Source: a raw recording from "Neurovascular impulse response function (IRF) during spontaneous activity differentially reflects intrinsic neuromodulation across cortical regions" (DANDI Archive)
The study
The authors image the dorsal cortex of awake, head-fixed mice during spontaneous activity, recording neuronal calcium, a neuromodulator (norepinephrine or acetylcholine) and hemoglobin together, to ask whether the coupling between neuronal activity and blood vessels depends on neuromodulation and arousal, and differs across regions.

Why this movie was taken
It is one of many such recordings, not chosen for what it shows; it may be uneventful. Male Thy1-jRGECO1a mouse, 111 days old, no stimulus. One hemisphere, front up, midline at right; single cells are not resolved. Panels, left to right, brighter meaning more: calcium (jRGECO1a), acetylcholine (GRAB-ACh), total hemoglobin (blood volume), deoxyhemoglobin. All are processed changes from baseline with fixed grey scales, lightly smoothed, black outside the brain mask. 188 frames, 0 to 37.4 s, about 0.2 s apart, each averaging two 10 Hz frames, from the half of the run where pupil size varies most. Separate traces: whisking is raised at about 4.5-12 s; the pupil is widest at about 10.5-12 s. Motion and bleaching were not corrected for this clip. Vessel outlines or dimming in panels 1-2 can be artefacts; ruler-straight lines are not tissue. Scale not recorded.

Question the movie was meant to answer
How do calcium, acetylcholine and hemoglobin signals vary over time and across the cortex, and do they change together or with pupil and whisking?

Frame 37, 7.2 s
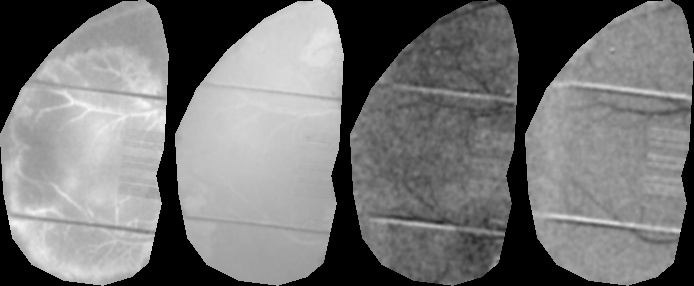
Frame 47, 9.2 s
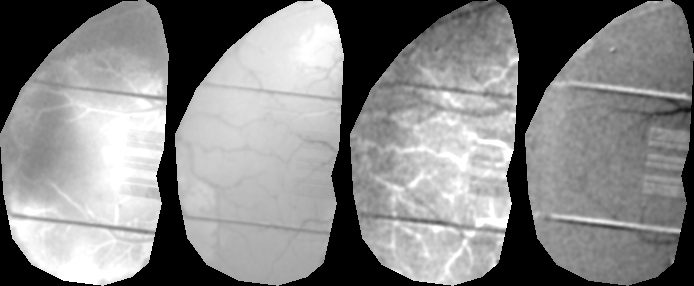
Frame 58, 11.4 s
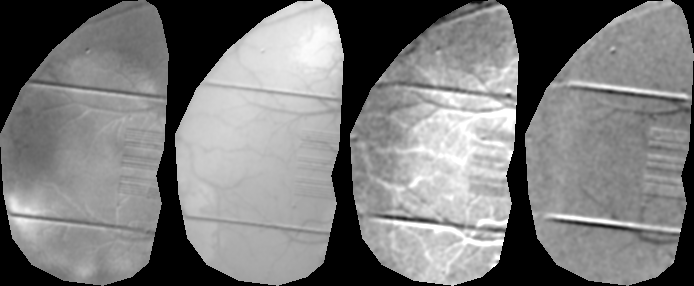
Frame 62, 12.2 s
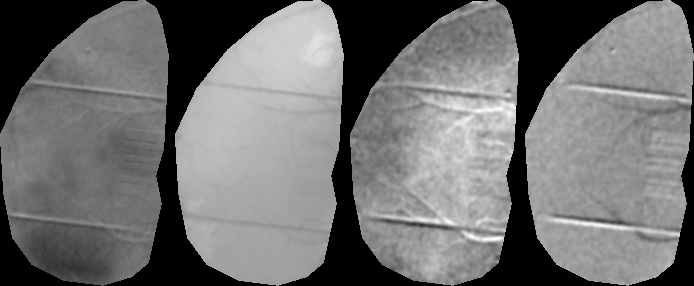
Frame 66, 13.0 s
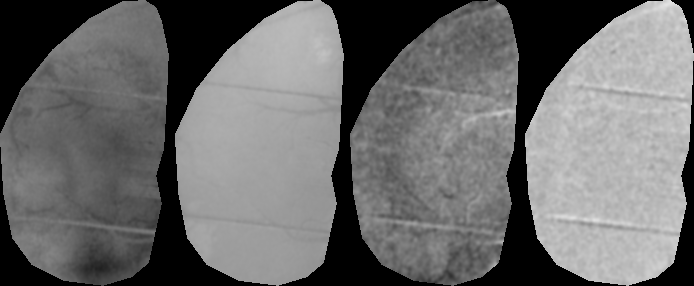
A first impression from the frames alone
Lateral cortex reverses its rank with state: quietest during whisking, among the most active at rest. From 7.2 to 11.6 s central, medial, frontal and posterior neurons surge while a lateral-central island stays relatively dark, most clearly at 9.2, 10.6 and 11.4 s. After whisking ends, the same area becomes a recurrent source of bursts (15.2, 16.0, 17.0, 20.2, 25.6, 30.8, 32.0 s). It was active in the first broad rise (about 5.4 s), so it can respond and then drops out. The notes call lateral cortex 'quiet' but do not point out the reversal. If this is whisker cortex, relative silence during sustained whisking is unexpected. Adaptation after onset, movement-related suppression or inhibition recruited by acetylcholine could explain it (inference). Blood absorption is an unlikely sole cause, because central cortex gains more blood yet stays brighter.

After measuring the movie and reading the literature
Lateral cortex lags in arousal, bursts at rest
When a resting mouse becomes aroused, most of the cortex brightens strongly but a side patch, probably whisker touch cortex, rises only weakly, although at rest that patch makes some of the strongest brief bursts.

First, what cannot be shown. Raw fluorescence, a whisker map and separate whisking and arousal events are not available, so blood correction, the identity of the patch and the cause stay untested. Regressing out hemoglobin removes most of the relation to acetylcholine, which counts against a blood-free reading but also removes neural signal that blood follows.

The patch is seen. With a region drawn only from the same mouse's other run, its rank fell to 0.01-0.02 at 9-12 s and was 0.94-0.95 at 13.5-16.5 s. Because rank flips can come simply from centring each pixel on its mean, I recentred every pixel on its own quiet level. The patch then rises less than 95-100% of cortex behind the frontal third in 6 of 6 movies (5 mice). In quiet frames it still holds 1.7-2.7 times its share of the brightest pixels, 6 of 6. In 10 of 10 activity onsets it falls behind central cortex, negligibly in one.

Three limits matter. The patch is not silent: it rises in 6 of 6 movies. It is not unique: the frontal pole rises even less in 5 of 6, and the lateral-frontal strip bursts at least as much in 4 of 6. The link to whisking itself is good only in this mouse. The first reader's idea that the patch responds and then drops out holds in the first bout, but it leads in only 3 of 10 and declines in 6 of 10.

Could blood be the cause? Central cortex gains more blood and bright vessel outlines suggest imperfect correction. But the calcium gap opens at about 6-8 s, before regional blood volume diverges at about 8.8 s, and leads it by 1.0-1.4 s in 6 of 6 movies. Blood may enlarge the contrast but is unlikely to create it.

The reader found relative silence in whisker cortex surprising. The nearest paper opened, PMC5883328, found by voltage imaging that arousal hyperpolarises barrel cortex while depolarising limb cortex. Barrel neurons make large slow fluctuations in quiet wakefulness and small fast ones in whisking (PMC6331430). Nearly half of barrel units fire less in whisking (PMC10860602), although another study found 91% firing more (PMC8253780).

The best account is a known state difference of whisker/face cortex, seen in calcium beside acetylcholine; what remains new is small. The source abstract does not report it; the paper was not found. Air-puff mapping and raw fluorescence aligned to many bouts would settle the rest.

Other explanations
1. Blood absorption or over-correction (about 10% as main cause, 35% as contributor). The deciding test, raw fluorescence before hemoglobin correction, cannot be run. For: vessels are bright in calcium at peaks; central HbT rises more (1.5 vs 0.3 uM); HbR gap is -0.5 to -0.7 uM from 6.8 s; regression on HbT and HbR cuts the ACh relation from r -0.63 to -0.09 (main) and -0.72 to -0.16 (run 2), which goes against a hemodynamics-free reading, although it also removes neural signal that blood follows. Against: the main-movie gap is -2.7 to -5.1% at 6.8-8.0 s while the HbT gap is -0.23 to -0.01 uM; it leads the HbT gap by 1.0-1.4 s in 6 of 6 movies, and active frames with little HbT gap still show -1.0 to -7.0% in 6 of 6, on 2 to 31 frames each.
2. Pure gain effect of mean-centred dF/F: largely explains the rank reversal as such (about 50%). It does not explain the resting enrichment, which survives recentring (1.7-2.7x, 6 of 6), nor the low gain itself.
3. Adaptation after onset (about 15% as contributor). The patch leads central cortex in the second before onset in only 3 of 10 bouts, and declines from 0-1 s to 2-4 s in 6 of 10. This goes against a general 'responds then drops out'.
4. Inhibition recruited by ACh: not testable here (about 10%).
5. Motion: makes edges, not a broad, consistently placed patch (about 3%).

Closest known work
PMC5883328 (opened), closest: widefield voltage imaging in mice. Locomotion and pupil dilation hyperpolarise barrel cortex, depolarise limb sensorimotor cortex, and depolarise auditory cortex at onset. Same: barrel falls behind limb cortex with arousal. Differs: voltage not calcium, running, no ACh; here absolute calcium rises. Left as new: only the calcium-plus-ACh version and the resting-burst enrichment of the same patch.
PMC6331430 (opened), review: barrel L2/3 cells show large slow fluctuations in quiet wakefulness, replaced by small fast ones in whisking, with little change in mean rate. Differs: intracellular, no map.
PMC10860602 (opened): of 82 barrel units, 49% decrease and 21% increase firing during whisking.
PMC8253780 (opened): 91% of barrel neurons rise in whisking, callosal axons fall; disagrees with silence.
PMC10120783 (opened): widefield calcium in locomotion; the passages read report no lateral dark island.
PMC6565743 (abstract only): barrel cells rise in running, fewer modulated by whisking alone.

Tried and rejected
Enrichment without recentring (2.2-3.7x) depends on each pixel's zero; replaced by the recentred test, which lowered it to 1.7-2.7x. Maps of relative calcium: the most negative 5% often fell on the frontal pole, not the patch. Hemoglobin regression: removes the ACh relation, not decisive. Onset lead: 3 of 10. Circular shifts, lateral minus central vs ACh: p 0.013 in Thy1_211, below 0.001 (no shift as extreme) in the other 5, but each is one short clip with 1-3 bouts. Excerpting: clips come from the half of each run with most pupil variation, which selects for state contrast; two-frame averaging and 1 px smoothing cannot create a regional patch, while mean-centring can create rank flips (tested above). A first script failed for a missing module.

